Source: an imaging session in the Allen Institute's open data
# Inhibitory neurons of visual cortex kept seeing after the mouse quit, then lost most of their response to each flash

Halfway through an hour of training, a mouse stopped working for water and doubled her running speed. The inhibitory neurons of her primary visual cortex changed little. They answered each repeated picture as strongly as before, and with the same preferences.

About twelve minutes later, the most visually driven of these cells lost three quarters of their flash response, possibly because something changed at the eye. The network did not fall silent. Its activity now swung widely over seconds, like a change in arousal, yet the swings were largely set by which picture was being flashed.

A comparison of the first and last thirds of this hour would suggest that task engagement controls visual inhibition. The minutes in between show that the two came apart. They also expose a slow, picture-dependent component of inhibition that had been present, more weakly, during the task itself.

## The circuit and the experiment

Cortical inhibition comes from several families of cells. From other work, parvalbumin (PV) cells follow local excitation quickly and restrain the cell bodies of excitatory neurons. Somatostatin (SST) cells inhibit dendrites and favour large, high-contrast stimuli. Cells containing vasoactive intestinal peptide (VIP) inhibit SST cells and are inhibited in return. Layer 1, at the surface, holds further types, including neurogliaform cells.

In this five-month-old female, inhibitory neurons of all families carried the calcium indicator jGCaMP8s. Nothing in the recording identifies a cell's family, so every such assignment below is a guess. Eight planes, 400 µm wide and 30 to 320 µm deep, were each imaged about 9.5 times a second, yielding 383 distinct, active cells. Responses are given as a percentage of each cell's average fluorescence during the first 31 minutes.

The mouse was at the training stage that brings natural pictures into a change-detection task; how often she had seen them before is unknown. One of eight pictures flashed for a quarter of a second, followed by half a second of grey, and repeated until another replaced it. Licking just after a change earned water. No flashes were omitted, and no pupil or eye measurements were available.

She ran almost continuously, and her hour had three parts. While **working** (minutes 0–31) she caught 69 of 105 changes and licked at 18% of the repeats on which a change could have come. While **off task** (minutes 33–42) she caught 3 of 52. In the **late** period (minutes 46–60) she caught 1 of 78.

## Inhibition alternates between picture cells and gap cells

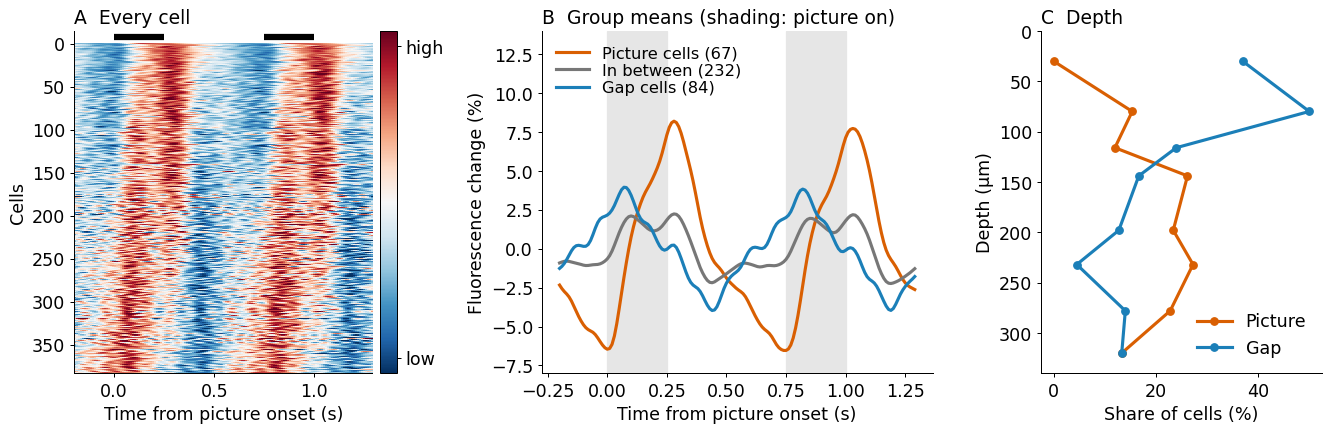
Nearly every cell, 381 of 383, followed the rhythm of the flashes, but at different phases. The phases form a continuum whose two ends are worth naming. The 67 "picture cells" (17%) rose by 12% on average with each flash and peaked 0.28 s after its onset. The 84 "gap cells" (22%) climbed by 4% during the grey interval, peaked just after the next picture appeared, and then fell. Every cell in both groups kept its direction of response on flashes not used to sort it. The remaining cells typically gave two small peaks, near the start and the end of the picture.

Gap cells lay high in the cortex. They made up 37% of cells in the top three planes (30–116 µm), half of those at 80 µm, and 12% of those deeper down. Picture cells made up 9% above and 23% below, and none of the 46 cells at 30 µm was one.

The flash responses of sixty picture cells identified the picture 73% of the time, against 32% for sixty gap cells and 12.5% by chance. Gap cells carried the picture mainly in their sustained activity. With that included, the two groups scored over 99% and 89%.

Gap cells resemble the VIP cells that Garrett and colleagues (2020) found ramping up between familiar pictures in this task, although the shallowest probably include layer 1 types. Picture cells plausibly include SST cells and some PV cells. Mutual inhibition would then produce the alternation: the picture drives one group, which holds down the other until the grey returns.

The climb therefore need not be a prediction of the next flash. In the single stretch of blank screen before the task, gap cells sat at 110% of their average level. They dropped to 94% in the first minute of flashing, then regained about half the loss. That fits a climb that is recovery from suppression. The climb did grow with exposure, however, from 2.9% in the first five minutes to 4.5% in minutes 15–31, so something in this circuit adjusts within a session.

## Quitting the task left the response to repeated pictures intact

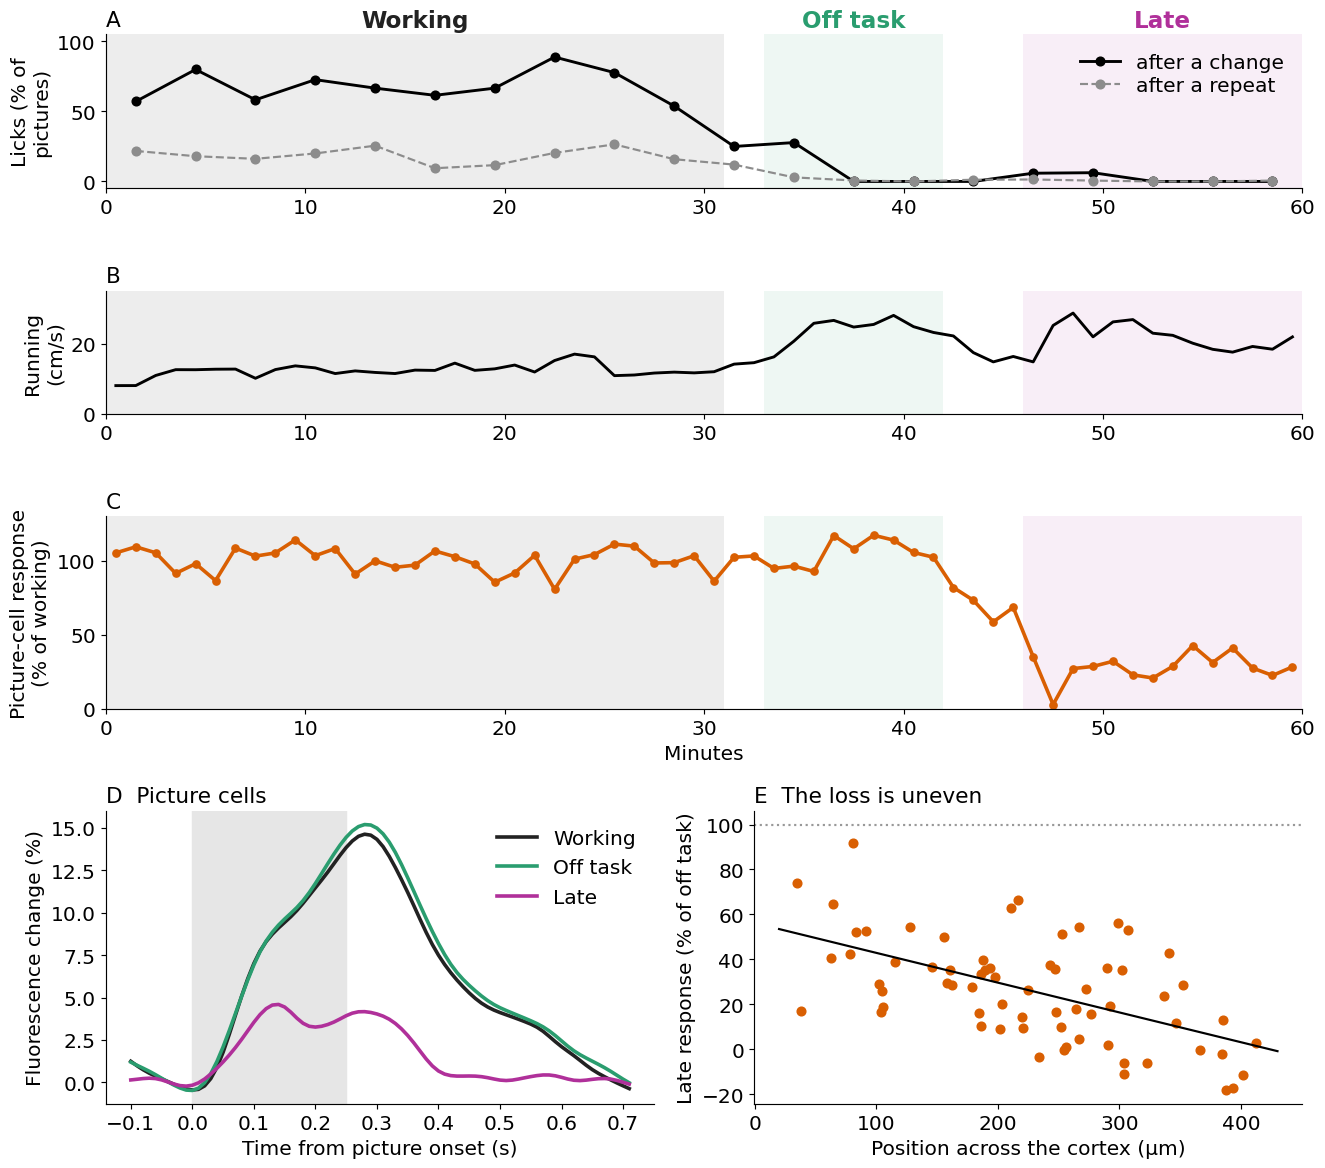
The mouse quit after about 0.7 mL of water, and her mean speed rose from 12 to 24 cm/s. Picture cells responded with 12.1% while she worked and 12.7% while she was off task, a ratio of 1.04 (95% interval 0.99–1.10). A readout of the population's flash responses, trained during work, named the picture on 89% of unseen working flashes and on 91% of off-task flashes. Responses came about 20 ms later, but this delay began with a change in the display's timing near minute 32, is probably technical, and is left out of the plotted curves.

Faster running could in principle have hidden a loss caused by disengagement. It did not: at a matched speed of 20–25 cm/s, picture cells gave 12.3% during work and 12.2% afterwards.

Two signals did shrink. The gap cells' climb fell from 4.5% in the second half of work to 3.7%, and it was about a fifth smaller at matched speed too. The extra response to a changed picture, averaged over all cells, fell from 5.3 to 3.5 percentage points. But that response had been falling all along, from 6.9 points in the first ten minutes to 4.9 and 4.6 in the next two stretches of work. Gradual habituation explains its decline as well as quitting does.

The alternation of inhibition thus seems to be driven by the visual stream, and does not need the animal to be working for reward. This mouse stayed active, drank occasional free drops of water and still slowed slightly after changes. One that quit by sitting still might give a different answer.

## The flash response then collapsed, unevenly across the cortex

Between about minutes 42 and 47, the picture cells' response fell from 12.7% to 3.3%, and it stayed low to the end. All 67 cells weakened, 55 of them by more than half. The first 150 ms of the response kept 47% of its size, while the later, sustained part kept 26%. The gap cells' climb halved.

The flash responses also changed their preferences. A typical picture cell's profile across the eight pictures correlated with its working profile at 0.81 off task, but at only 0.39 late. The late profile was itself repeatable (0.69), so this was more than noise. The readout trained during work fell to 47% correct, and retraining restored it only to 64%. Yet the pictures still reached the cortex: with sustained activity included, a retrained readout named them on 97% of late flashes.

The mouse slowed from 25 to 15 cm/s during the collapse, but the response did not return when she sped up again, and the loss was just as large at matched speed. Nor did the signal fade, since the population's mean fluorescence was 6% higher than off task. The focus drifted by 4–12 µm over the hour, but the collapse took only minutes and appeared at every depth that held picture cells. It also appeared in the neuropil, the mesh of inhibitory fibres between cell bodies, which should be insensitive to small shifts of focus.

The best clue is that the loss had a direction. Picture cells in one third of the field kept 38% of their response, those in the middle kept 24%, and those in the far third kept 18%. The neuropil showed the same slope in all eight planes. Picture cells had shown no such slope when the mouse quit.

Position in this cortex corresponds to position in the visual field, so one part of the scene apparently lost more than its neighbour. My best guess is that the image in the eye was degraded or displaced, by a drooping lid, a film of secretion or a sustained shift of gaze. That would account for the gradient and the altered preferences, which a uniform drop in arousal would not easily do. It also fits the finding that SST cells favour high contrast (Millman and colleagues, 2020).

Two observations keep the question open. That study found that VIP cells prefer low contrast, yet the median gap cell's average level did not rise. And besides slowing during the collapse, the mouse lost interest in free water after about minute 50, so her internal state was still changing. Without a view of the eye or the screen, the cause remains unknown.

## Each picture sets a standing level of inhibitory activity

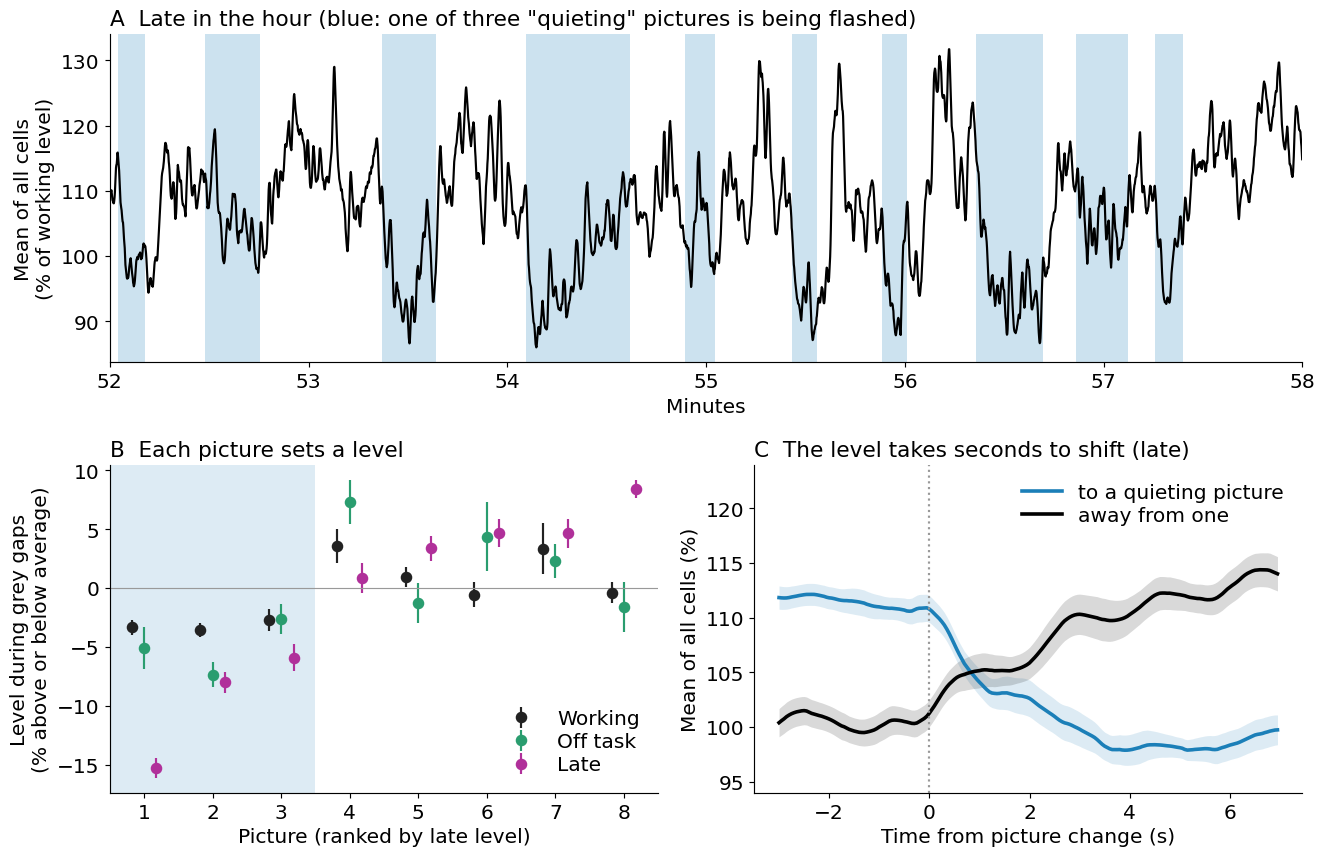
Apart from the response to each flash, the population held a standing level of activity that lasted through the grey intervals. This level depended on which picture was being repeated. The same three pictures gave the lowest levels in all three periods, averaging 5 percentage points below the others during work, 8 off task and 14 late.

The spread between the highest and lowest picture reached 24 points late, seven times the picture cells' remaining flash response. Picture identity predicted roughly a fifth, a third and finally 77% of the variation in level from one run of repeats to another, tested on runs left out of the fit. With the picture sequence shifted in time, the late figure reached only about 20% at most. Running speed predicted none of this variation.

Late in the hour, 290 cells were reliably lower during the three quieting pictures and 25 were higher, 8 of them even before the neuropil signal was removed. The drop was about 15–18 points in the upper 200 µm and 8 points in the two deepest planes. After a switch, the level fell halfway in about one second, or recovered halfway in about two. Stray light from the screen could not build up so slowly or persist through the grey. Dimming by blood vessels may contribute, but would not push cells in opposite directions.

The effect looks like suppression. During the brief blank screen that ended the session, the population sat at 113% of its working level, close to where the five other pictures held it (109–117%). The most quieting picture held it at 92%. Pictures that still evoked larger flash responses in picture cells tended to leave lower standing levels (correlation −0.79, over only eight pictures), the opposite of what lingering calcium would produce. That relation was weak or absent before the collapse.

Two mechanisms seem possible, both guesses. Certain pictures may recruit a slow inhibition within the cortex that outlasts each flash and accumulates. Alternatively, the pictures may differ in how bright they appear from the eye's position, despite being matched overall, and so shift retinal adaptation or pupil size. Pupil constriction is known to drive retinal activity that reaches mouse visual cortex (Lapanja and colleagues, 2025). Most of the effect's growth came with the collapse, but it was present beforehand, so the collapse cannot be its only cause.

Some of what looks like internal state in these cells is therefore set by the picture, though not all of it. During work, one shared fluctuation carried 23% of the cells' second-to-second variance even with picture identity accounted for, and running predicted only about 5% of the swings in the population mean. Arousal is a likely source of the rest.

## The change signal reports the screen and says little about the choice

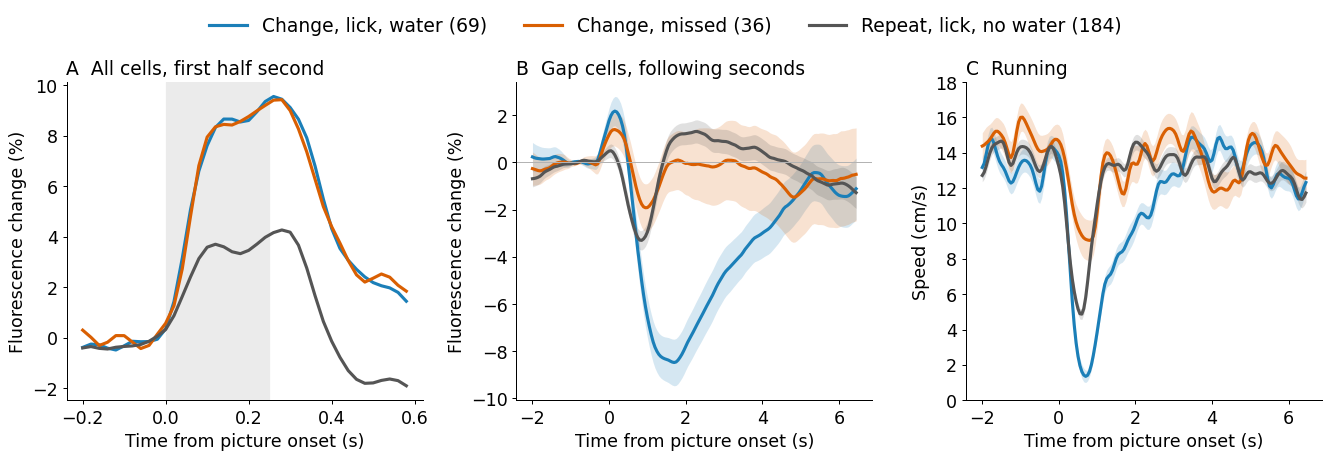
During work, a changed picture raised the average cell by 8.5%, against 3.1% for a repeat. The boost was reliable in 282 cells (74%, or just over 40% with the strictest removal of neuropil), and almost no cell showed the reverse. It was similar at all depths and included 70% of the gap cells. It was already present in the first 150 ms, well before the typical lick at 0.52 s, and it was gone by the next flash. The population distinguished a change from the preceding repeat on 92% of single flashes.

Yet the cells gave the same response whether or not the mouse acted: 8.2% on hits and 8.0% on misses, each with a standard error of about 0.5. Fifteen of the 36 misses drew a mistimed lick, but the other 21 gave the same response. When she licked at an unchanged picture, the cells gave 3.3%, against 3.2% when she rightly held back. Only 4% of those false alarms carried a change-like pattern, compared with 3% of ignored repeats.

Little foretold a false alarm either. None of the three groups shifted its mean level in the preceding 0.7 s. The full pattern across cells gave a weak hint, scoring 0.56–0.60 on a scale where 0.5 is chance and 1 is perfect. The picture and her recent behaviour alone scored 0.55.

The likely mechanism for the boost is adaptation. Repetition weakens the inputs that carry one picture, and a new picture arrives through fresh inputs that excite most interneurons together. Her errors probably arose beyond these cells, although the excitatory neurons beside them were not observed.

## Drinking quiets most of the inhibitory network

After a rewarded lick, activity fell below its earlier level in 228 cells (60%) and rose in only 19. Between 1 and 2.5 s after the change, gap cells were down by 7.8% and intermediate cells by 5.6%. Picture cells stayed near their earlier level, but nearly 4 points below where a missed change left them. The gap cells reached their trough at 1.7 s and recovered by about 5 s. Over the same 1–2.5 s window they were essentially unchanged after missed changes (−0.4%) and after unrewarded licks (+0.4%).

The mouse braked whenever she licked, and braking did matter briefly. A false alarm cancelled the gap cells' next climb (0.2% instead of 4.3%), and similar slowing without a lick halved it. But those dips ended within about a second. The long dip after water outlasted her slowing, and more than four fifths of it remained once running speed was allowed for.

This runs against a simple expectation. Szadai and colleagues (2022) found that reward activates most VIP cells across the cortex during early learning of an auditory task. Here the most VIP-like cells were the most suppressed. One possibility is that settling down to drink withdraws the drive, perhaps cholinergic, that keeps superficial interneurons active in a running animal. Water and sustained licking cannot be separated, however, because a hit brought about 13 licks and a false alarm typically one or two.

## Similarity depends weakly on distance, sideways and in depth

Neighbouring cells shared picture preferences only modestly. For pairs in different planes, the correlation between preferences fell from 0.12 within 50 µm of sideways distance to 0.05 beyond 300 µm. Depth mattered about as much. The correlation was 0.13 for cells in planes less than 100 µm apart and 0.07 for those further apart.

Flash-to-flash fluctuations were shared more evenly, falling only from 0.069 to 0.053 across the field. Both sideways slopes exceeded those found with cell positions shuffled. Stricter removal of the neuropil signal roughly halved the correlations but left the slopes visible. A cell's role counted for more than its sideways position: two picture cells fluctuated together at 0.081, whereas a picture cell and a gap cell did so at 0.043.

This is the pattern expected if interneurons pool excitation from overlapping parts of the visual map, while also receiving inputs that span the whole patch. Those widely shared inputs would explain why a changed picture, a drink of water and a quieting picture each moved most of these cells in the same direction, even though an ordinary flash set them alternating.

